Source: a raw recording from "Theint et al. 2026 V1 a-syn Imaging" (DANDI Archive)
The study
Lewy body dementias involve alpha-synuclein aggregates in cortical neurons and impaired visual perception. Thy1-jRGECO1a mice were injected in primary visual cortex (V1) with alpha-synuclein pre-formed fibrils, which seed aggregates, or a control solution, and imaged awake through a cranial window over the following months.

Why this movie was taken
It is one of many recordings of spontaneous or visually evoked activity, here 3 months after injection; which injection this mouse got is not stated. Two-photon imaging of upper-layer V1, awake and head-fixed. jRGECO1a brightens when neurons and their processes fire; aggregates are not reported. Left: fluorescence. Right: the same field as dF/F against each pixel's 30th percentile, black 0% to white +60%; faint flickering grain is photon noise. By protocol, gratings in one of 8 directions were shown to the opposite eye for 1 s, with 3 s of gray between; onset times and directions are unknown. Excerpt of raw frames 401-1000 of 1500 (10 Hz), 4 averaged per frame: 150 frames, 0.4 s apart, 0 to 59.6 s; 1.1 µm pixels. Frames were rigidly aligned; motion in depth and bleaching are uncorrected. The clip was not chosen for its content and may be uneventful.

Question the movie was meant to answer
Does activity in this field change during the recording, and if so where, when, and with any regular timing?

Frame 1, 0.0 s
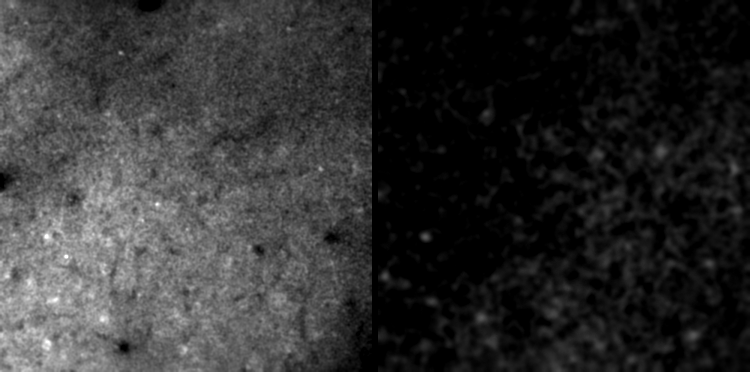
This is upper-layer mouse V1, a dense felt of dendrites and axons fed by small vessels. The jRGECO1a-filled neuropil forms a nearly continuous grainy sheet, interrupted by dark holes and streaks where unlabelled blood vessels cross or run through the plane. Few cell bodies stand out, so most of the signal probably comes from processes, including apical dendrites of deeper pyramidal cells; the small bright puncta could be dendrites in cross-section, boutons or indicator-filled debris.

When these neurons spike or receive strong input, calcium enters through voltage-gated channels and synaptic receptors, binds the indicator and brightens it, then is pumped out over several hundred milliseconds. A grating should recruit cells tuned to its direction, while arousal or locomotion can lift the whole neuropil together. The study asks whether seeded alpha-synuclein alters such activity, but this frame cannot reveal aggregates or the injection given.

The network is now near its baseline. Much of the field is at or below its reference level, with a weak, patchy rise across the neuropil on one side and a few faint compact spots that may be active somata or dendrites. One frame cannot separate that haze from slow depth drift or bleaching, nor show whether a stimulus is on.

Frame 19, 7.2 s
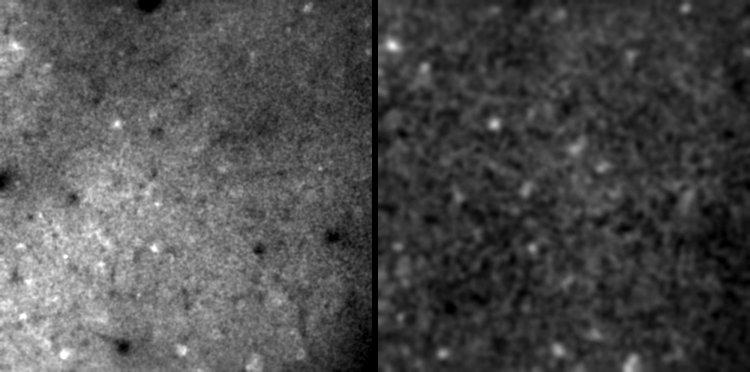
Individual neurons are firing in brief, scattered bursts over a shared rise and fall of the neuropil. Soma-sized spots light up in different places from one moment to the next, and at 1.2 s one is a ring, as expected when the indicator fills cytoplasm but spares the nucleus. This corrects my first note: cell bodies are in this plane, but many stand out only when active. The strongest, just beside the lower vessel, was faint at 0 s, burst at 3.6 to 4.4 s and was nearly gone by 4.8 s, fitting a spike burst followed by calcium clearance. A second soma, in the upper centre, fired with it at 4.0 s.

The neuropil dips at 0.8 s, is about 11% above reference at 3.6 s, falls below it field-wide at 4.8 s, and is about 14% above it now. Shared synaptic input, arousal or a grating could do this. The vessel gaps keep their place and contrast, so any depth shift is small. The 3.6 s spacing is close to the 4 s grating cycle, but two rises cannot establish a rhythm.

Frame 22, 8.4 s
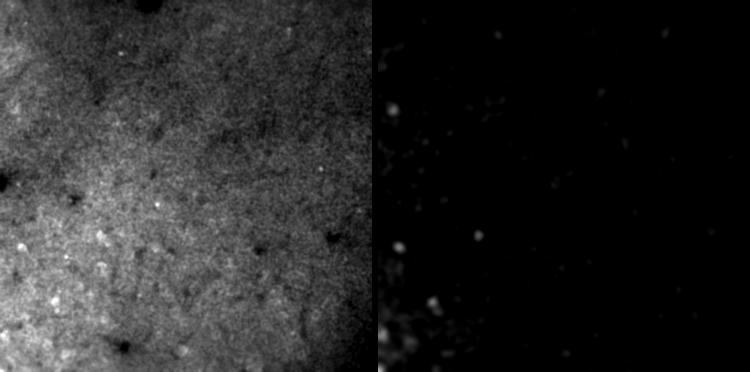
The shared neuropil signal collapses within about 0.8 s, while a few neurons stay elevated. It is still high at 7.6 s, about 13% above reference, when several soma-sized spots light up together; it weakens by 8.0 s and lies about 6% below reference by 8.4 s. Falling spiking and synaptic drive, followed by calcium clearance and unbinding from jRGECO1a, could produce so quick a decline.

Individual cells follow their own timing. The soma beside the lower vessel, which burst at 3.6 to 4.4 s, fires again at 7.6 and 8.0 s and is gone by 8.4 s, whereas an elongated pair of spots nearby persists, probably two adjacent active cells or a soma with its dendrite. Their persistence shows that the drop is not simply uniform loss of light, and the vessel gaps and a steady punctum remain in place.

This second fall comes 3.6 s after the one at 4.8 s, and the lower-vessel soma has repeated about 4.0 s after its first burst. That is compatible with a grating cycle but not yet proof of one.

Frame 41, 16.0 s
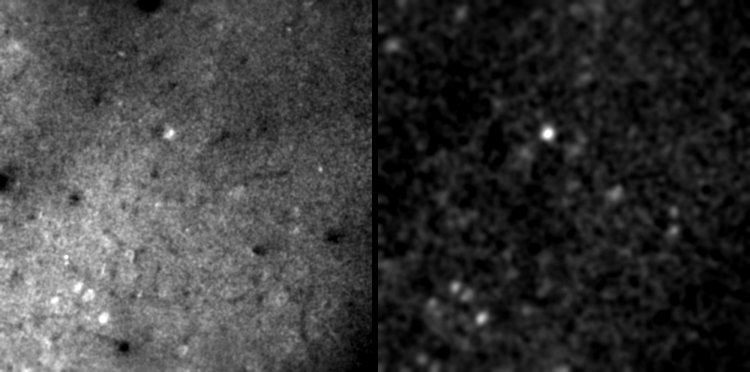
The network runs through two more shared rises, and one neuron now keeps a clear 4 s beat. The neuropil stays below reference through 9.6 s, climbs to about 9% above it at 10.8 s, declines slowly to a low near 13.2 s, and rises again to a modest peak at 15.6 s, easing slightly by 16.0 s. The 10.8 s rise falls between grating-spaced peaks at 3.6, 7.2 to 7.6 and 15.6 s, so the neuropil carries other drive too.

Single cells are more regular. The soma near the lower vessel is active at 11.6 to 12.0 s and again at 15.6 to 16.0 s, with little signal between, continuing its bursts near 4.0 and 7.6 s. The elongated pair from 8.4 s appears to recur at 12.0 s and more weakly at 16.0 s. The brightest soma now, in the upper centre, was silent at 14.8 s and is the one that fired at 4.0 s; it stayed quiet at 8 and 12 s. A neuron that answers some cycles and not others is what tuning to grating direction would produce.

The residual signal lies along one edge at 8.4 s and the opposite edge at 9.6 s, so shared drive is probably not uniform across the field.

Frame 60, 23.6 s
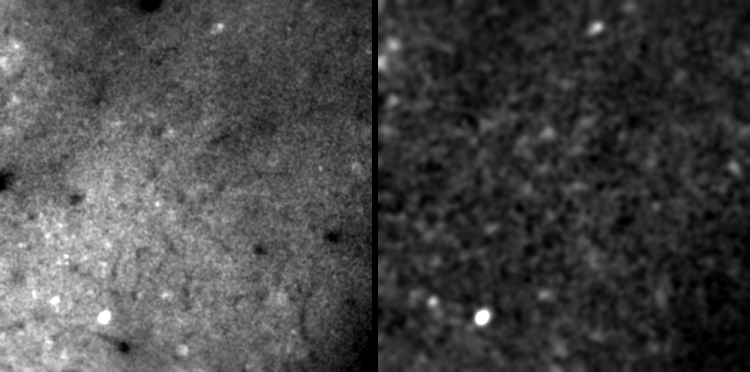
The neuropil rhythm blurs while the neuron near the lower vessel keeps its own. The neuropil collapses by 16.4 s, reaches about 10% below reference at 16.8 s, rebounds to 6% above it at 17.6 s and then fades to near reference through 20.0 s. A group of somata lights up with a small rise at 20.4 s. The neuropil next lifts field-wide at 22.0 to 22.4 s, dips sharply below reference at 22.8 s, and is raised again now, about 11% above it.

The soma near the lower vessel fires moderately at 19.2 to 20.0 s, although the neuropil is almost flat, and is now the brightest cell after starting at 23.2 s. It has therefore been active near 4, 7.6, 12, 16, 20 and 23.6 s, with no cycle missed. So regular a beat, partly independent of the shared signal, makes repeated visual input more likely, with the neuropil response perhaps scaled by arousal or grating direction. The upper-centre soma that dominated at 16.0 s was gone by 17.2 s, stayed silent near 20 s, and is only faint now.

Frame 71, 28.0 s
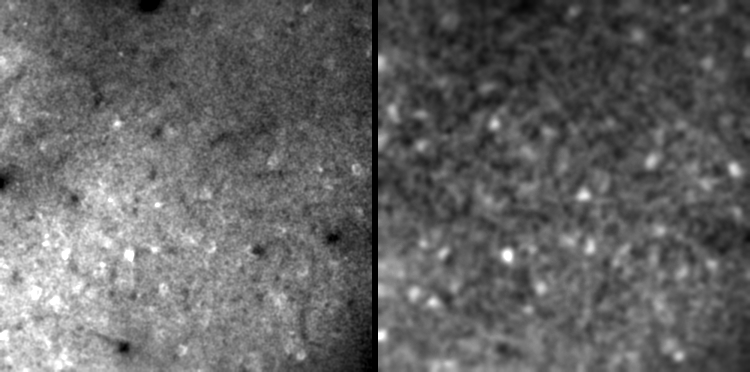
The network falls quiet, then recruits many neurons in two steps. The neuropil peaks at 24.0 s, drops nearly to reference by 24.4 s and stays low through 26.0 s apart from a small rise at 24.8 s. The soma near the lower vessel is still strong at 24.4 s, fades through 24.8 s and is nearly gone by 25.2 s, as expected when spiking stops and calcium is cleared. It fires again at 27.6 s, 4.0 s after 23.6 s, and by 28.0 s hardly stands out above the raised neuropil.

A modest rise at 26.4 s, about twice as strong in the upper half as in the lower, includes a close pair of active spots. The neuropil then lifts broadly to about 14% above reference at 27.6 s and 22% at 28.0 s, with many scattered somata, several ring-shaped. Neighbouring cells therefore probably share a drive but differ in tuning or threshold.

The large rise comes 4.0 s after the peak at 24.0 s and fits the grating spacing. The smaller one at 26.4 s falls between cycles, so arousal, spontaneous input or a delayed visual response may be added.

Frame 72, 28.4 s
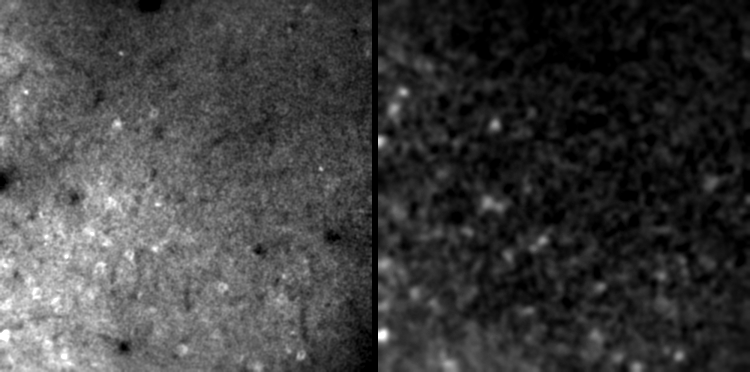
The shared drive stops, and the neuropil's calcium clears almost at once. Within 0.4 s the neuropil drops from about 22% to 7% above reference, remaining highest toward the left and lower edges. In other Thy1-jRGECO1a mice, imaged under light anaesthesia, signals halve in only about 110–180 ms after the last visual response (PMC6181368), so clearance alone can account for a fall of this speed once spiking and synaptic input cease.

Individual cells outlast the field. The brightest soma of 28.0 s dims but remains in place as a faint ring, and a few others stay active, as slower decay or continued firing in single neurons would produce. Several other somata fade as different ones become visible against the darker background. The vessel gaps and the lower vessel's side streak keep their shape and contrast, so the tissue did not move far in depth. A shift of a few micrometres could still change how some somata look.

This fall comes 4.0 s after the one at 24.4 s, so it also fits a response that ends with each grating.

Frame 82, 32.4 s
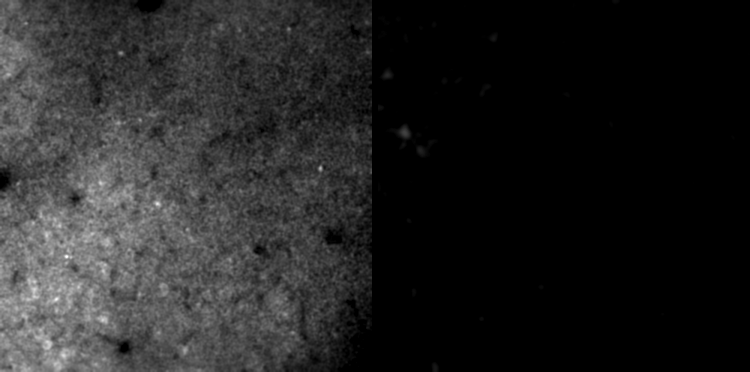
A small group of neurons keeps firing while the neuropil is quiet, then that group falls silent and the next cycle brings only a weak response. By 29.6 s the neuropil is slightly below reference, yet several compact somata remain bright. One in the centre strengthens from 29.2 s, is still strong at 30.4 s and has nearly gone by 31.2 s, the time course expected of a spike burst and calcium clearance. The soma beside the long vessel streak is bright at 29.2 s, weak at 29.6 s and bright again at 30.4 s; the streak stays in view throughout, so two separate bursts are the simpler reading.

The neuropil lifts weakly at 31.6 to 32.0 s, about 4 s after the 28.0 s high, and the soma near the lower vessel fires again at 31.6 to 32.0 s, keeping its beat. The neuropil then collapses by 32.4 s to about 9% below reference, with faint residual spots mainly near the left-hand vessel. Reduced synaptic drive probably explains the fall. The small field-wide response shows that gain varies from cycle to cycle even when this cell answers.

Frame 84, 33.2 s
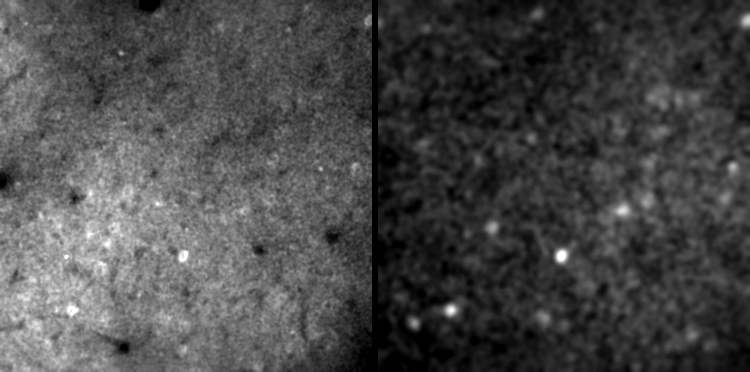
The network switches from a deep low to a broad, moderate rise within about 0.8 s, led by a few strongly active neurons. At 32.8 s the neuropil lifts slightly first toward the right side, and by 33.2 s it is about 12% above reference and raised almost everywhere, probably reflecting renewed synaptic drive or arousal.

The brightest neuron, a ring-shaped soma in the lower centre, is inconspicuous at 32.8 s and strong 0.4 s later, as a spike burst could produce. It is the same soma that stood out as a ring at 1.2 s, exactly 32.0 s, or eight grating cycles, earlier. If the eight directions run in a fixed order, one stimulus would return at that interval. Two other somata are already faintly active at 32.8 s and strengthen in place, which supports real calcium entry.

This high comes only 1.2 s after the weak one at 32.0 s, and the soma near the lower vessel barely takes part. It is therefore an extra rise within the cycle rather than a break in the 4 s beat, perhaps a delayed visual response, spontaneous input or arousal.

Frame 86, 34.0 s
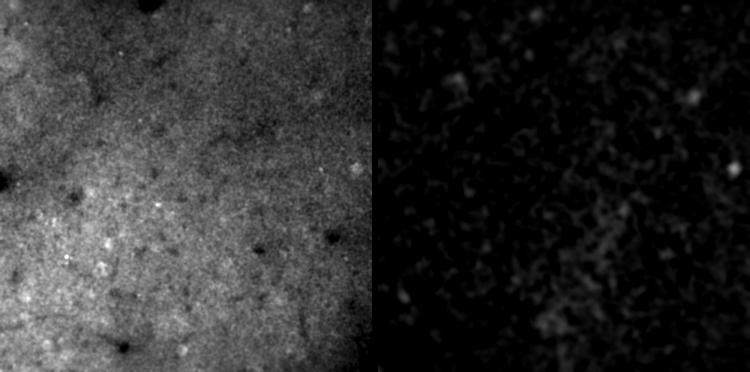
The network drops back from its shared rise in two stages, somata first and neuropil second. At 33.6 s the neuropil reaches its peak for this rise, about 13% above reference, yet the ring-shaped soma that dominated at 33.2 s has fallen to about half and its bright lower-left neighbour is gone. Declines this quick are within reach of calcium clearance in this mouse line, in which signals halved in under 200 ms in other work (PMC6181368), so these cells probably fired a brief burst and stopped. A different cell low in the field is active for that frame only.

By 34.0 s the neuropil is back at reference, with a weak residue running from the lower centre toward the upper right. The soma near the right edge strengthens at 33.6 s and stays active through the collapse, so real firing there outlasts the shared signal. The vessel gaps do not change, so reduced synaptic drive probably causes most of the fall. It comes 1.6 s after the low at 32.4 s, too soon for successive gratings to explain both, and marks the end of the extra rise.

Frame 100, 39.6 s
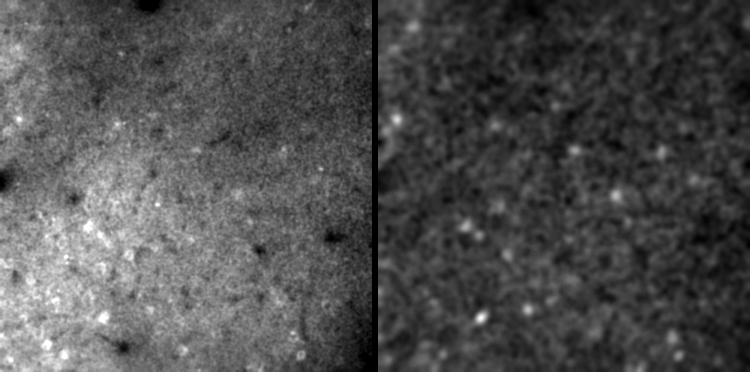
Two neurons fire strongly with a modest shared rise, the network then falls to its deepest low, and a second rise follows 4 s after the first. At 35.2 to 36.0 s the soma near the lower vessel and another in the upper centre are bright, while the neuropil peaks about 8% above reference at 35.6 s and is near reference by 36.0 s. The upper-centre soma trails a faint curved process, probably a dendrite filled with spike-driven calcium; a chain of neighbouring processes would look similar.

The same pair fired together at 4.0 s, 32 s or eight grating cycles earlier, as neurons answering the same direction in a repeating sequence would. Both fade by 36.8 s, when the neuropil is well below reference. It reaches its minimum, about 14% below, at 37.2 s. Steady bright puncta do not dim with it, so the low is not lost light and probably reflects reduced drive.

The neuropil recovers by 38.0 s and is raised field-wide by 39.6 s, with a largely different set of somata. The cell near the lower vessel returns then, having been active about every 4 s since 3.6 s with no cycle missed.

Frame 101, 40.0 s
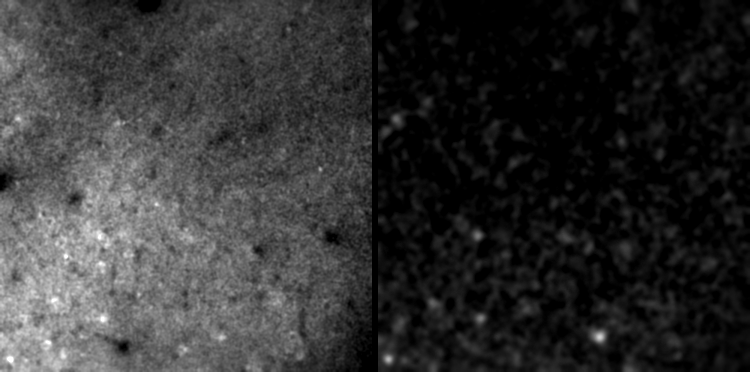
The network's shared signal collapses within 0.4 s as drive ends. The neuropil goes from about 14% to 2% above reference, with more residue in the lower half, and the scattered somata in the centre are lost together. A bright cell in the lower left disappears even from the raw fluorescence while its close neighbour stays, so neighbouring neurons stop at different moments. Clearance in this mouse line is fast enough for such losses, and the vessel pattern is unchanged, so a large depth shift is unlikely.

Some activity survives. The soma near the lower vessel dims but remains in place, compatible with decay after its burst at 39.6 s. A lower-centre soma, at most faint at 39.6 s, becomes the strongest, probably firing anew as its neighbours stop.

This collapse comes 11.6 s after the one at 28.4 s, close to three grating cycles, with falls at 32.4 and 36.4 s between them. The repeated drop about 0.4 to 0.8 s after each burst of the lower-vessel soma suggests that both follow the end of the same stimulus, although movement or arousal triggered by stimuli could produce similar timing.

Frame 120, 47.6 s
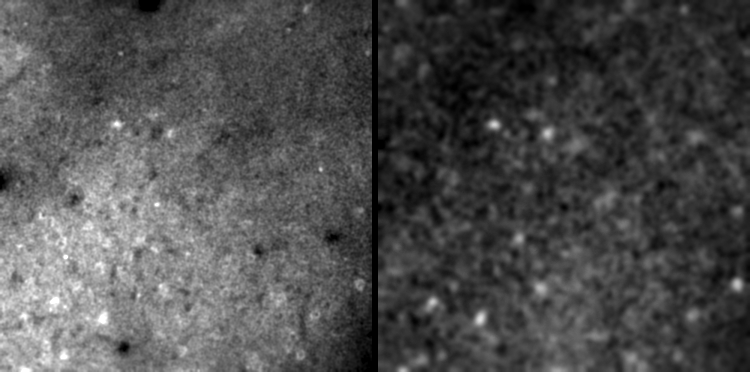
The network is mostly quiet, then produces two shared rises 4.0 s apart that recruit some of the same neurons. The neuropil stays near reference through 42.4 s apart from a small rise at 42.0 s, though one soma in the lower centre stays active in place at 41.2 and 42.4 s, suggesting sustained firing. The neuropil falls about 8% below reference at 42.8 s, jumps to 9% above it at 43.6 s, and at 44.0 s remains raised mainly in the lower half, with a cluster of strongly active somata at lower left. It drops again at 44.4 s, is low through 45.6 s, recovers partly by 46.4 s and is raised field-wide now.

The soma near the lower vessel, still dim at 40.0 s, is bright at 43.6 to 44.0 s and again now, but not at the lows. It has answered every 4 s cycle so far, which is now the best evidence for grating timing. At least one upper-centre soma also recurs. The lower vessel's side streak is equally visible in the rises and the lows, so these returns are real firing rather than one depth coming back into focus.

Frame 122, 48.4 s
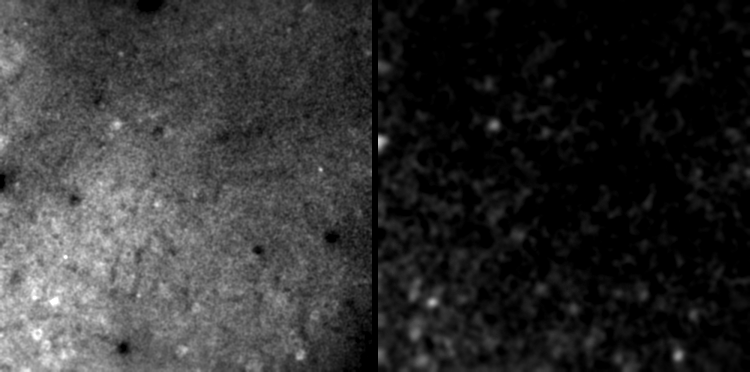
The network's shared signal collapses again, while single neurons end their bursts at different times. The neuropil eases only slightly by 48.0 s, then falls to about reference by 48.4 s, with residue mainly toward the left and lower edges.

Of the two upper-centre somata, the left one dims at 48.0 s and reappears at 48.4 s, while its neighbour strengthens at 48.0 s and is then lost. That neighbour is the soma that dominated at 16.0 s, now active 32 s later, and it also fired at 4.0 and 36.0 s. Eight grating cycles separate each pair, so it probably prefers particular directions in a sequence that repeats. The vessel gaps and the lower vessel's side streak persist in all these frames, so a change of depth is not needed to explain the exchange.

The soma near the lower vessel weakens and is then lost, which fits the end of firing and calcium clearance. A lower-left neighbour stays active.

This collapse follows those at 28.4 and 40.0 s by 20.0 and 8.4 s, near multiples of 4 s. That supports grating-related timing, with stimulus-linked arousal as an alternative.

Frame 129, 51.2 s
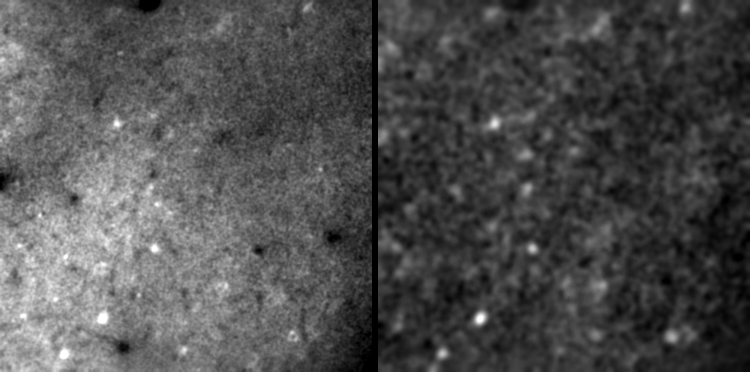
The network fires in a staggered sequence beneath two shared rises, the second reviving the soma near the lower vessel. The neuropil partly recovers to about 7% above reference at 49.6 to 50.0 s, is lower at 50.4 and 50.8 s, then lifts field-wide to 14% at 51.2 s. A soma beside a small left-centre vessel emerges at 49.2 s, peaks at 49.6 s and is nearly gone by 50.4 s, compatible with a brief burst. A central soma strengthens from 49.2 s and stays active through both phases, as does one near the lower-left edge, suggesting sustained firing that is partly independent of the shared signal.

The soma near the lower vessel is silent at 50.8 s and the brightest now, 3.6 s after 47.6 s. The vessel's side streak remains visible through that onset, making real calcium entry more likely and a simple return of one depth less so. This strengthens grating timing for this cell. The smaller neuropil rise at 49.6 to 50.0 s, in which it takes no part, is a mid-cycle event like those at 33.6, 38.0, 42.0 and 46.4 s.

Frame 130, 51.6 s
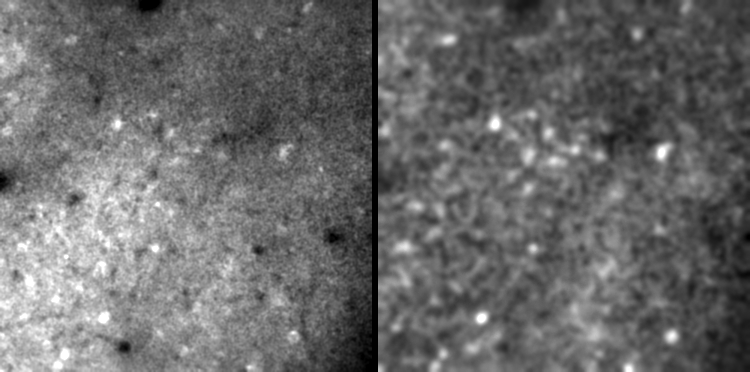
The network's shared rise is still building, so 51.2 s was its onset rather than its peak. Within 0.4 s the neuropil brightens from about 14% to 24% above reference, almost equally in every quarter of the field, and a cluster of upper-centre somata becomes active together. This is the largest shared response yet and fits growing synaptic drive that brings more neurons to spiking threshold.

The soma near the lower vessel stays strongly active and a weaker central soma persists in place, so calcium entry or slow clearance continues in both. The vessel's side streak is still visible, which again supports real firing in that cell.

A dark vessel-like streak stands out in the right-centre neuropil, beside the upper-centre cluster and a newly bright soma to its right. The vessel is present throughout; it carries no indicator, so it looks darker as the tissue around it brightens. The vessel pattern as a whole does not shift, so the newly bright cells are probably recruited by firing, with at most a small contribution from movement into focus.

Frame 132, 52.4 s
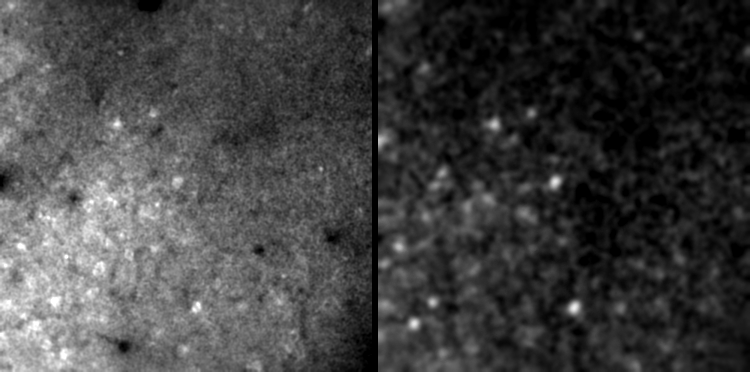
The network's shared rise ends in a field-wide fall, but individual cells take different courses through it. The neuropil is still about 21% above reference at 52.0 s and falls to 8% by 52.4 s, lowest toward the upper right, with residue at left and lower left.

The soma near the lower vessel weakens at 52.0 s and is nearly lost by 52.4 s. The vessel's side streak stays visible, so the end of firing and calcium clearance probably explain its loss. A lower-centre soma, faint at 52.0 s, strengthens in place as its surroundings darken, which suggests real firing. A row of central somata appears only at 52.0 s; a single short burst in each is plausible, since this indicator line clears within a few tenths of a second.

This collapse comes 4.0 s after that at 48.4 s, and 12.4 and 24.0 s after those at 40.0 and 28.4 s. With falls also at 32.4, 36.4 and 44.4 s, I was too dismissive of the rhythm mid-movie. The intervening dips are added events rather than breaks in it, although stimulus-linked arousal would look similar.

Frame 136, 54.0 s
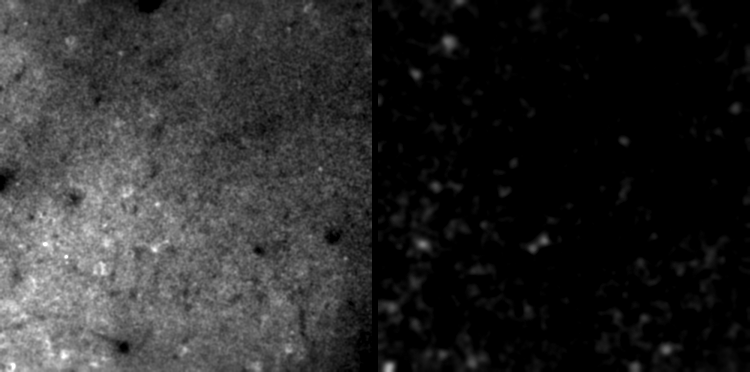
The network makes a brief second rise after its collapse, then settles back to reference. The neuropil rebounds to about 12% above reference at 52.8 s with several active somata, falls to 3% by 53.2 s and drifts just below reference by 54.0 s. The first step of this decline is as fast as the earlier collapses, as expected if each reflects the end of drive followed by quick calcium clearance.

The lower-centre soma fits the same course: strong at 52.4 and 52.8 s, it weakens by 53.2 s and is gone by 53.6 s, as after a spike burst. The brightest soma at 52.8 s, near the small left-centre vessel, also dims in place at 53.2 s. By 54.0 s a compact central spot has become a branched form, perhaps active processes showing against the darker neuropil; the vessel pattern does not change enough to require a shift in depth.

Rises also followed the falls at 32.4 and 48.4 s, but after 1.2 to 1.6 s rather than 0.4 s. This one may therefore be a late part of the large 51.6 s response rather than a fixed second component of each cycle.

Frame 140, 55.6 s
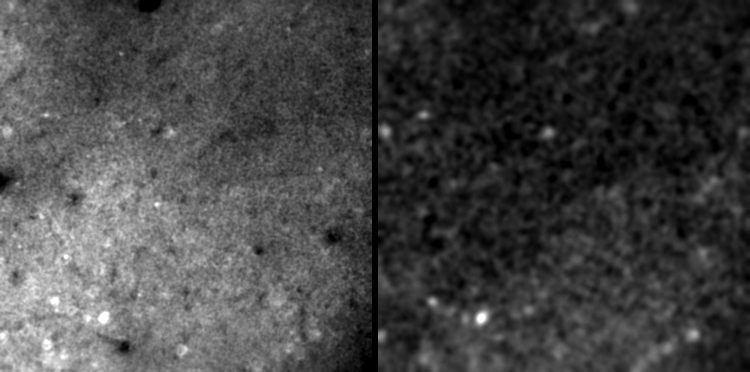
The network climbs out of its quiet state in two steps, and the soma near the lower vessel fires again on schedule. From 54.4 s the neuropil lifts weakly, reaching a modest rise by 54.8 s that favours the upper and left parts; it partly fades by 55.2 s as the lower half begins to rise, and that second lift spreads through the lower and right neuropil by 55.6 s. Separate waves of synaptic drive are the likelier cause, since the vessel pattern shows no tilt or defocus. The central branched form is lost by 55.2 s.

The soma near the lower vessel is already active at 55.2 s and the brightest cell 0.4 s later, as in a spike burst. The vessel's side streak persists, again favouring real calcium entry. Its onset comes 4.0 s after the one at 51.2 s, so this cell has now been active near the same phase of every 4 s cycle since 3.6 s. Neighbouring somata that appear abruptly at lower left probably join the same response.

